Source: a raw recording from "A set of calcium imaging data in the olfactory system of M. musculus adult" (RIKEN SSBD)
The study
In vivo two-photon GCaMP imaging of sensory neurons and of mitral/tufted cells, comparing activity during nasal airflow (natural breathing, artificial sniffing or continuous flow) and during odors at several dilutions.

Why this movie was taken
It is one trial of many in a series on mechanosensory (airflow) responses, not chosen for what it shows. It films olfactory sensory neuron cell bodies in the olfactory epithelium; the site and an odor of unknown identity are inferred from the folder name 'OE_odor'. GCaMP (variant not recorded) brightens when calcium rises. Artificial sniffing is inferred at one cycle per 0.6 s. Stimulus times are not recorded; odor onset is put at about 49 s, an inference from sampled trials of the series. Both panels show the same 509 x 24 µm strip, 0.66 µm per pixel. Top: gray fluorescence. Bottom: dF/F against the mean of 42-47 s; black no change, red +18%, yellow +48%, white +90% or more, blue -15%, cyan -30%. There are 282 frames, 0.106 s apart, each the mean of 3 scans, covering 30.0 to 59.8 s of a 60 s recording. Spatial blurring is applied; motion and bleaching are not corrected, and airflow may move the tissue.

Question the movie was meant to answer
Does fluorescence in the sensory neuron cell bodies change during artificial sniffing or around the inferred odor time, and if so where and when?

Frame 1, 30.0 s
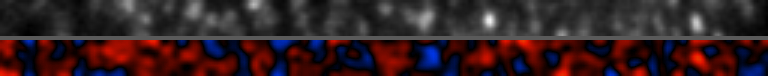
The strip crosses a packed layer of olfactory sensory neuron cell bodies. Each mature neuron sends a dendrite to the mucus, where its cilia meet the air, and an axon to the olfactory bulb. From other work, each usually expresses one odorant receptor type [PMC4111858]; binding raises cAMP, opens cyclic nucleotide-gated channels and lets in calcium, and a calcium-activated chloride current adds to the depolarization. Firing then opens voltage-gated calcium channels, probably the main source of what somatic GCaMP reports. Many of these neurons also respond to airflow pressure, apparently through the same cAMP cascade, so sniffing alone could drive them. The trial asks whether these cell bodies follow the inferred 0.6 s sniff cycle, and whether an odor near 49 s recruits a subset.

At 30.0 s, well before that time, a few somata stand out brightly among many dim ones, which may reflect GCaMP level, resting calcium or focal depth as much as activity. Relative to 42-47 s, most of the strip sits only slightly higher, about 3% on average with patches near 10%, and no group of cells is strongly active. The slight excess could be higher calcium now, but later bleaching, tissue shift or noise would give the same mosaic, so one frame cannot show sniff-driven activity.

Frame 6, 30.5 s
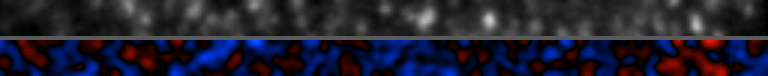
The neurons' fluorescence slips from slightly above to slightly below the 42-47 s reference along most of the strip, falling mainly between about 30.2 and 30.4 s and still low at 30.5 s. The shared fall is only about 5%, overlaid by larger local patches, and it appears in bright somata and in the dim tissue between them. Bleaching now looks a poor explanation for the earlier excess, since it would not leave this moment dimmer than 42-47 s.

A shared fall in calcium as one sniff's drive wanes is possible, but somatic calcium clearance and GCaMP unbinding usually take longer. More likely airflow shifted the epithelium slightly through the focal plane. The bright soma toward one end supports movement: it goes from raised to flanked by paired positive and negative patches as its outline tilts. Some cells around it stay raised, so the change is not uniform. Less than one inferred 0.6 s cycle has passed, so rhythm remains untested.

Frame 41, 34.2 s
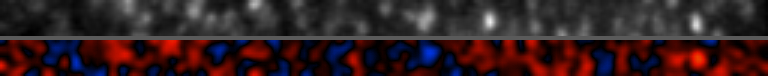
The sensory neurons now show a weak shared rhythm, not a lasting calcium response. Fluorescence rises and falls together about every 0.6 s, with high moments near 32.4, 33.0, 33.7 and 34.2 s and low ones between them, as expected if each artificial sniff acts on the whole epithelium. The average swing is only about 3-5%, though single patches reach 10% or more. Bright somata and dim tissue share it, and it repeats too quickly for slow drift. Small movement of the tissue with each pressure change is likelier than synchronous firing, but a small airflow-driven calcium signal could look similar.

Averaged over whole cycles, most of the strip stays level, so bleaching is not evident. The bright soma near one end rises and falls with the rhythm, up to 10-14% in its high phases, with no sustained gain. The flank of a mid-strip soma is the exception: it stays about 10% low throughout, probably a small offset from its reference position, though lower calcium in an adjoining cell is possible.

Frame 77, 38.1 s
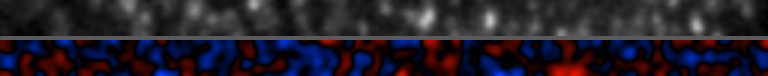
Most of the sensory neurons keep rising and falling slightly with the inferred sniff cycle, without any clear calcium transient of their own. High moments return near 34.8, 35.4, 36.0, 36.6, 37.2 and 37.8 s, and the strip dips below reference between them. Averaged over each cycle, its level stays within about 1% of reference, so neither a lasting excess nor a loss is present. Bright somata and dim tissue still change together, and movement explains this best.

The bright soma near one end follows the same rhythm; its low moment at 38.1 s is not an end of activity. The low flank of the mid-strip soma recovers slowly between about 35.5 and 38 s, which favors a positional offset over a lasting calcium difference.

One small soma at the strip's edge is raised by about 6-9% on average, most near 36-37 s, and is only starting to ease by 38.1 s. Weak spontaneous calcium entry is possible, but slow lateral drift could also bring more of it into view.

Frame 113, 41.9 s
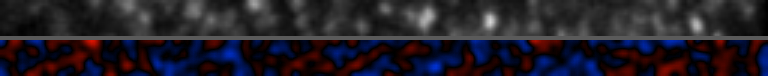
The sensory neurons show no sustained or shared calcium rise before the inferred odor, only the continuing weak rhythm of about 0.6 s. The strip is slightly high near 38.5, 39.0, 39.7, 40.3, 40.9 and 41.5 s and slightly low between these moments. A dim stretch beside a bright mid-strip soma goes with it and stays at reference on average, so no separate event is present there. Slight movement with each sniff plus noise remains the simplest explanation, although a small sniff-driven signal could be hidden in it.

The small edge soma loses its excess gradually, from about 7% to none by 41.9 s once the rhythm is averaged out. Such slow fading beside the strip's border fits drift of the tissue better than a burst of calcium entry, without excluding a weak change in activity. The bright soma near one end swings below reference in low phases such as 38.7-39.3 s but hardly changes on average. These cells therefore appear to be near resting calcium, still ready to reveal an odor response.

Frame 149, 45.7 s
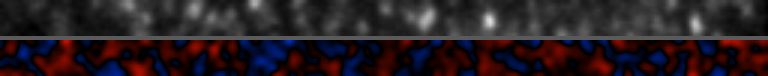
The sensory neurons again show only the weak, shared rhythm rather than a lasting response. High moments near 43.2, 43.8, 44.4 and 45.0-45.1 s, about 2-3% above reference, alternate with lows near 43.0, 43.7, 44.1 and 44.7-44.8 s. A bright mid-strip soma reaches only about 6% at 43.8 s and the one near the end about 12% at 44.4 s, while dim tissue rises at the same moments. Such a quick, shared rise and fall favors slight tissue movement plus noise over firing in particular cells.

These moments lie inside the 42-47 s reference, so highs and lows must balance there. The rhythm has now repeated for some 15 s at a steady 0.6 s spacing, so it is very probably locked to the artificial sniff. The sniff's pressure is therefore the likely drive, but the frames do not by themselves separate tissue displaced by that pressure from calcium entering mechanosensitive neurons.

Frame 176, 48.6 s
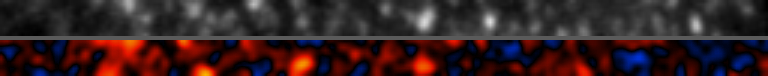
A subset of sensory neurons probably begins to take in calcium at about 48.45 s. Until then the strip only repeats its sniff rhythm, slightly high near 46.2, 46.9, 47.5 and 48.0-48.1 s and slightly low in between. At 48.45 s, while most tissue is still in a low phase, four separate cells already stand about 10-20% above reference: a small dim soma, the lower part of a bright mid-strip soma, and one soma at each edge. By 48.6 s they reach roughly 25-35%, amid a broader weak rise on that side that comes on time for the next sniff.

This differs from the earlier shared swings. Two other bright somata barely change and some tissue toward the far end stays low, so uniform axial movement fits poorly. Selective recruitment is what different odorant receptors would produce, and the timing is close to the inferred 49 s onset, which may be slightly late. Local tissue shift remains possible, especially at the edges; sustained growth at these cells would favor odor-driven firing.

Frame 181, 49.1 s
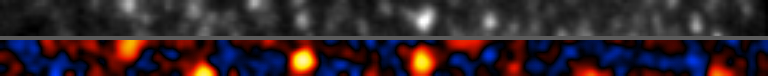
A few sensory neurons keep taking in calcium while their neighbours do not, which makes odor-driven firing the best explanation. The small dim soma climbs from about 30% above reference to roughly 70%, in two steps at 48.7 and 49.1 s. The lower part of the bright mid-strip soma rises more gradually, from about 25% to 50%, and the soma at the strip's lower edge goes from about 35% to 60%, mostly by 48.9 s. The upper-edge soma gains less, to about 40%. The broad weak rise at 48.6 s was not part of this response: the tissue between these cells is back at or slightly below reference by 49.0-49.1 s, as after earlier sniffs.

Two other bright somata stay near or below reference, as expected if only cells with a suitable receptor respond. The differing rises could reflect receptor affinity or odor arrival through mucus. A weaker spot at the edge near the far end appears from 48.9 s and could be another recruit or lateral shift. Less than one sniff cycle has elapsed since the response began, so sniff locking of the response itself is untested.

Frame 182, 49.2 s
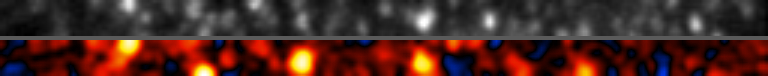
The recruited sensory neurons stay high in calcium, but much of the new change is a weak rise shared across the strip. Within 0.1 s the tissue between the responders goes from about reference to about 4% above it on average, in dim areas as well as bright somata. That is fast for somatic calcium in so many cells, so slight tissue movement is likelier. It comes about 0.6 s after the similar broad rise at 48.6 s, in step with the sniff rhythm seen since the beginning.

On top of this, the small dim soma and the lower-edge soma brighten further, to roughly 80-85%, consistent with continued odor-driven calcium entry. The upper-edge soma jumps from about 40% to 75%, which may combine calcium entry with movement into view. The bright mid-strip soma gains little, and a low patch lies beside it, suggesting displacement. The weak spot near the far end fades from about 30% to 15% as the strip brightens. It ran opposite to the sniff rhythm before the odor too, so movement probably hides part of it and recruitment there stays open.

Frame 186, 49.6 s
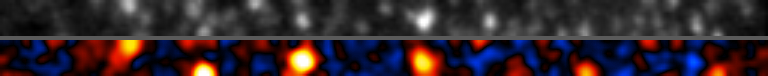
A selected set of sensory neurons holds its calcium high while the shared rise disappears around it, strengthening the case for odor-driven firing. The small dim soma brightens from about 80% to at least 90% above reference, the lower-edge soma reaches nearly that level, and the bright mid-strip soma fluctuates between about 50% and 70%. Meanwhile the surrounding tissue falls from about 4% above reference to about 1% below it by 49.6 s. Continued calcium entry is probably balancing or exceeding clearance in the responders.

The broad signal has gone high, low, high and low since 48.6 s in step with the sniff rhythm present before the odor, which again fits tissue movement. The upper-edge soma eases with it, so part of its jump was probably movement.

A weaker soma at the lower edge in the far half stays about 35-40% up, a likely recruit. A few dimmer cells, including one at the upper edge, remain roughly 10-20% up even in this low phase and may be weak recruits. The spot near the far end returns by 49.4 s, so its earlier loss did not rule out recruitment; movement may modulate a responding cell there.

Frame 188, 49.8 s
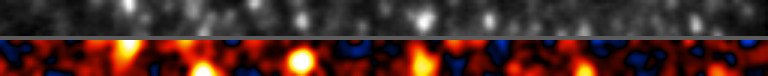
The olfactory sensory neurons that responded keep their calcium high as a third shared rise since recruitment sweeps the strip. The tissue between them goes from slightly below reference at 49.6 s to about 3% above it at 49.8 s. Broad highs at 48.6, 49.2 and 49.8 s continue the 0.6 s rhythm of the earlier recording with no break at recruitment, so the sniff, not the odor, sets it.

Movement still explains most of this rhythm. The upper-edge soma again jumps, from about 50-55% to around 90%, while the spot near the far end again weakens, repeating their opposite changes at 49.2 s, although each sniff could also deliver a pulse of odor-driven calcium. The patch that brightens abruptly at the upper edge nearby, to about 40%, was still about 15% up in the low phase just before. It is probably a weak recruit whose brightness the rhythm modulates.

The lower-edge soma in the far half climbs from about 40% to 50-60%, already partly by 49.7 s, strengthening its case as a responder. The small dim soma is at the display limit, but its fluorescence is still rising, so calcium is probably still building there.

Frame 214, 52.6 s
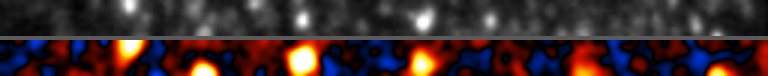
Calcium in the responding sensory neurons climbs to its highest level so far, as expected if odor keeps driving them to fire. The small dim soma and its lower-edge neighbour pass the limit of the change scale, but their fluorescence keeps rising until about 52 s, to roughly twice that limit. The bright mid-strip soma climbs from about 60% to 90% by 51 s and holds, and the upper-edge soma also strengthens. Two bright neighbours do not respond.

The spot near the far end is now probably a true recruit: it remains raised throughout, reaching about 70% at 50.8 s, but weakens when the tissue is broadly high, as at 52.2 s. Sniff-linked movement probably modulates its view. The upper-edge patch falls to about 10% in low phases such as 52.6 s, yet averages 25-30% across sniffs, so it is a weak recruit. A few other dim cells average 15-20%.

The far-half lower-edge soma peaks earliest, near 90% at 51.0-51.5 s, then falls to about 40% by 52.6 s. That is below its level in the earlier low phase at 50.8 s, so adaptation or weakening drive may be starting there, with movement adding to the dip.

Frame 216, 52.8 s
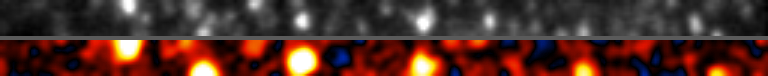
The responding sensory neurons hold their high calcium while another weak rise sweeps the tissue around them. Areas near reference at 52.6-52.7 s average about 4% above it by 52.8 s, five inferred 0.6 s cycles after the high at 49.8 s. The rhythm has kept its phase, strengthening the link to sniffing.

Movement again explains the opposite edge effects: the upper-edge soma brightens with the rise while the recruit near the far end shrinks from about 65% to 50%. The nearby upper-edge patch goes from about 10% to 35%, and a bright upper-edge neighbour from about 10% to 25%. The rhythm accounts for these quick jumps, but both cells have stayed above reference on average for more than two seconds, so weak odor responses probably lie beneath.

The far-half lower-edge soma recovers from about 40% to 65-70% by 52.7 s, before the broad rise, and holds. The deepest dip was therefore partly brief, but the cell remains well below its 90% near 51 s, and even its high phases are lower, so weakening drive or adaptation is likely.

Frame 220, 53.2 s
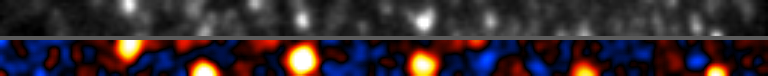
The responding olfactory sensory neurons keep their high calcium as the weak rise around them reverses again, as expected if odor still drives only a subset. The small dim soma and the neighbouring lower-edge soma stay at or near the display limit, and the bright mid-strip soma holds at roughly 90%, while the tissue between them goes from about 3% above to 1-2% below reference by 53.2 s.

The fall is not simultaneous: the middle and far parts are already close to reference at about 53.0-53.1 s, while the part around and beyond the upper-edge soma stays about 3% up and turns low only by 53.2 s. Slight tilting of the epithelium with airflow could produce this, though sniff-driven calcium fading unevenly is not excluded.

Edge cells again follow opposite courses. The upper-edge soma and the patch near it weaken, while the recruit near the far end climbs from about 45% at 53.0 s to 80%. The far-half lower-edge soma fluctuates around 55%. Movement explains these reversals better than new firing.

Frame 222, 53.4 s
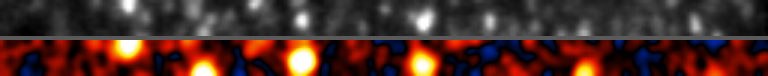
The responding sensory neurons stay high in calcium through another broad rise, as expected with odor drive continuing about five seconds after recruitment. The small dim soma and its lower-edge neighbour remain at or near the display limit, and the bright mid-strip soma holds near 90%. The surrounding tissue peaks again at 53.4 s, about 3% above reference and one inferred 0.6 s cycle after 52.8 s, so the rhythm keeps its sniff-like phase.

The recruit near the far end goes from about 80% to 25% in 0.2 s, while the upper-edge soma strengthens. Somatic calcium and GCaMP usually clear more slowly, so displacement is likelier than the recruit falling silent. A simple sideways shift across the border fits poorly, because the far-half lower-edge soma brightens at the same moment, from about 55% to 65%. Uneven movement in depth, taking one cell out of focus and others in, is a better guess.

The tissue near the upper-edge soma turns high by 53.3 s and much of the far half only by 53.4 s. Since the far half also fell first, a smaller rise there now explains the staggered timing as well as tilting does.

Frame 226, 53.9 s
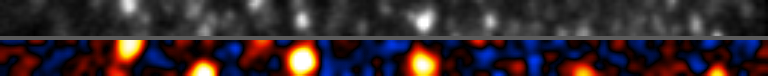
The recruited sensory neurons keep their high calcium as the broad rise fades again, so odor probably still drives the same subset. The small dim soma stays beyond the display limit with its lower-edge neighbour, and the bright mid-strip soma between about 75% and 90%. Around them the tissue becomes patchy by 53.5-53.6 s and is slightly below reference on average by 53.9 s, about one inferred sniff cycle after the low at 53.2 s.

The recruit near the far end regains about 40% within 0.1 s, by 53.5 s, and climbs slowly to nearly 50%. That quick return supports displacement over silencing. The upper-edge soma weakens mainly at 53.9 s, again the opposite course.

The far-half lower-edge soma slides from about 65% to 45%. Sniff-linked movement contributes to such dips, but its high phases have also fallen, from about 90% near 51 s to about 65% now. Weakening drive or adaptation in this neuron is therefore likely, while its fellow responders remain close to their peaks.

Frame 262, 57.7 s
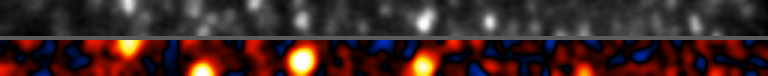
Calcium declines in all the recruited sensory neurons, the first general sign that odor drive is weakening. The small dim soma stays at the limit of the change scale, but its fluorescence shows the response falling from about 90% to 70% of its peak, and its lower-edge neighbour falls to about 60%. The upper-edge soma weakens from about 55 s onward. The bright mid-strip soma drifts more slowly, from nearly 90% above reference to about 70%. The far-half lower-edge soma sinks unevenly from about 45% to 25-30%, continuing a decline that began first in this cell. The weak recruits also fade.

Movement explains this poorly: the fall lasts through many sniffs, and at 57.7 s the surrounding tissue is in a high phase, when the upper-edge soma used to brighten. The recruit near the far end is down to about 15% at 57.7 s, but that phase used to hide it, so part of its loss is displacement.

Receptor adaptation or odor ending, with calcium then cleared slowly, would both fit; odor offset is not recorded. Cells fall at different rates, so a single shared cause such as bleaching is unlikely.

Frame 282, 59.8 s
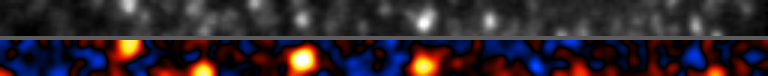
The recruited sensory neurons are slowly losing calcium but have not returned to baseline when the recording ends, about 11 s after recruitment. The small dim soma shows a smaller saturated core, and its fluorescence response is down to about 60% of its peak. Its lower-edge neighbour now varies between about 60% and 90% above reference, roughly half its own peak. The upper-edge soma averages about 70% and the bright mid-strip soma eases to about 60%. The last moment is a low phase of the tissue rhythm, but the decline persists when averaged over sniffs.

The recruit near the far end returns to about 40% by 58.4 s, so its disappearance at 57.7 s was mostly displacement; it stays below its earlier 70-80%. The far-half lower-edge soma varies between about 15% and 45% with the sniffs, near 25% on average.

Gradual decline in separate cells fits adaptation or fading odor followed by slow clearance. The weak tissue rhythm continues to the end at about its earlier size and still gives no clear evidence of sniff-driven calcium.

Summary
Olfactory sensory neurons detect odor with cilia in the mucus. From other work, receptor binding raises cAMP, opens cation channels and drives firing, and GCaMP in the cell body reports the calcium that follows. Each neuron usually expresses one odorant receptor type [PMC4111858], so an odor should recruit only some cells.

From 30 to about 48.4 s, no neuron showed a clear lasting response. Fluorescence rose and fell by about 3-4% on average every 0.6 s, in somata and dim tissue alike, and this rhythm ran with the same phase through the whole recording. At about 48.45 s, scattered somata began to take in calcium. Six responded strongly and at least three or four dim cells weakly, by 15-30%. The strongest passed 90% above reference by 49.4-49.6 s and kept rising until about 52 s, while tissue between them stayed within a few percent of reference. One weaker responder peaked near 51 s and declined first; the others began to decline by about 54-55 s, the strongest to about half or 60% of their peak by 59 s. None of the six returned to baseline.

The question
The movie answers partly. Around the inferred odor time, the answer is clearly yes: six separate somata brighten from about 48.45 s, or within the next second, and are still raised at 59.8 s. Compare 41.9 s, a weak mosaic, with 49.6 and 53.2 s, where the same cells stand out. In three other trials of the same field the same cells respond at nearly the same time. Odor as the cause is probable, but stimulus times and identity are not recorded, and none of these trials is a blank control.

For sniffing, fluorescence does change, at 0.6 s per cycle from the start, along most of the strip. Whether calcium changes is not settled. Dim tissue takes part, one border cell runs exactly opposite, another bright soma hardly changes, and somata shift by roughly 0.1-0.2 µm in time with the rhythm, so movement explains most of it. Small sniff-driven calcium could be hidden beneath.

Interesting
1. The sniff rhythm does not clearly grow when odor recruits the cells. As a fraction of each cell's fluorescence it is about 5-6% before and during odor in the two edge somata nearest one end, about 3% in the small dim soma, and near zero in the bright mid-strip soma. Somatic calcium therefore shows no clear pulse with each sniff, perhaps because slow clearance smooths it; other work reports sensory neuron responses locked to respiration in awake mice [PMC9354957]. Confidence is moderate. A calcium-independent label, continuous flow and slower sniffing would test it.

2. The strong responders lie apart, and resting brightness does not predict which cells respond. Two very bright somata stay within a few percent of reference, with no convincing suppression. This fits scattered receptor choice. Confidence is moderate for the pattern, which repeats across trials, and low for its generality, since the strip is narrow. Wider fields, followed by receptor identification in the imaged cells, would test it.

3. Responders differ in time course. The far-half lower-edge soma peaks near 51 s and falls to about a third of its peak by 57 s, while the bright mid-strip soma keeps more than three quarters. It declines while the others are near their peaks, so odor ending alone does not explain it. Faster adaptation, receptor affinity or local odor delivery could. Confidence is moderate, helped by the same order in the other trials. Traces across dilutions, with recorded odor onset and offset, would separate these causes.

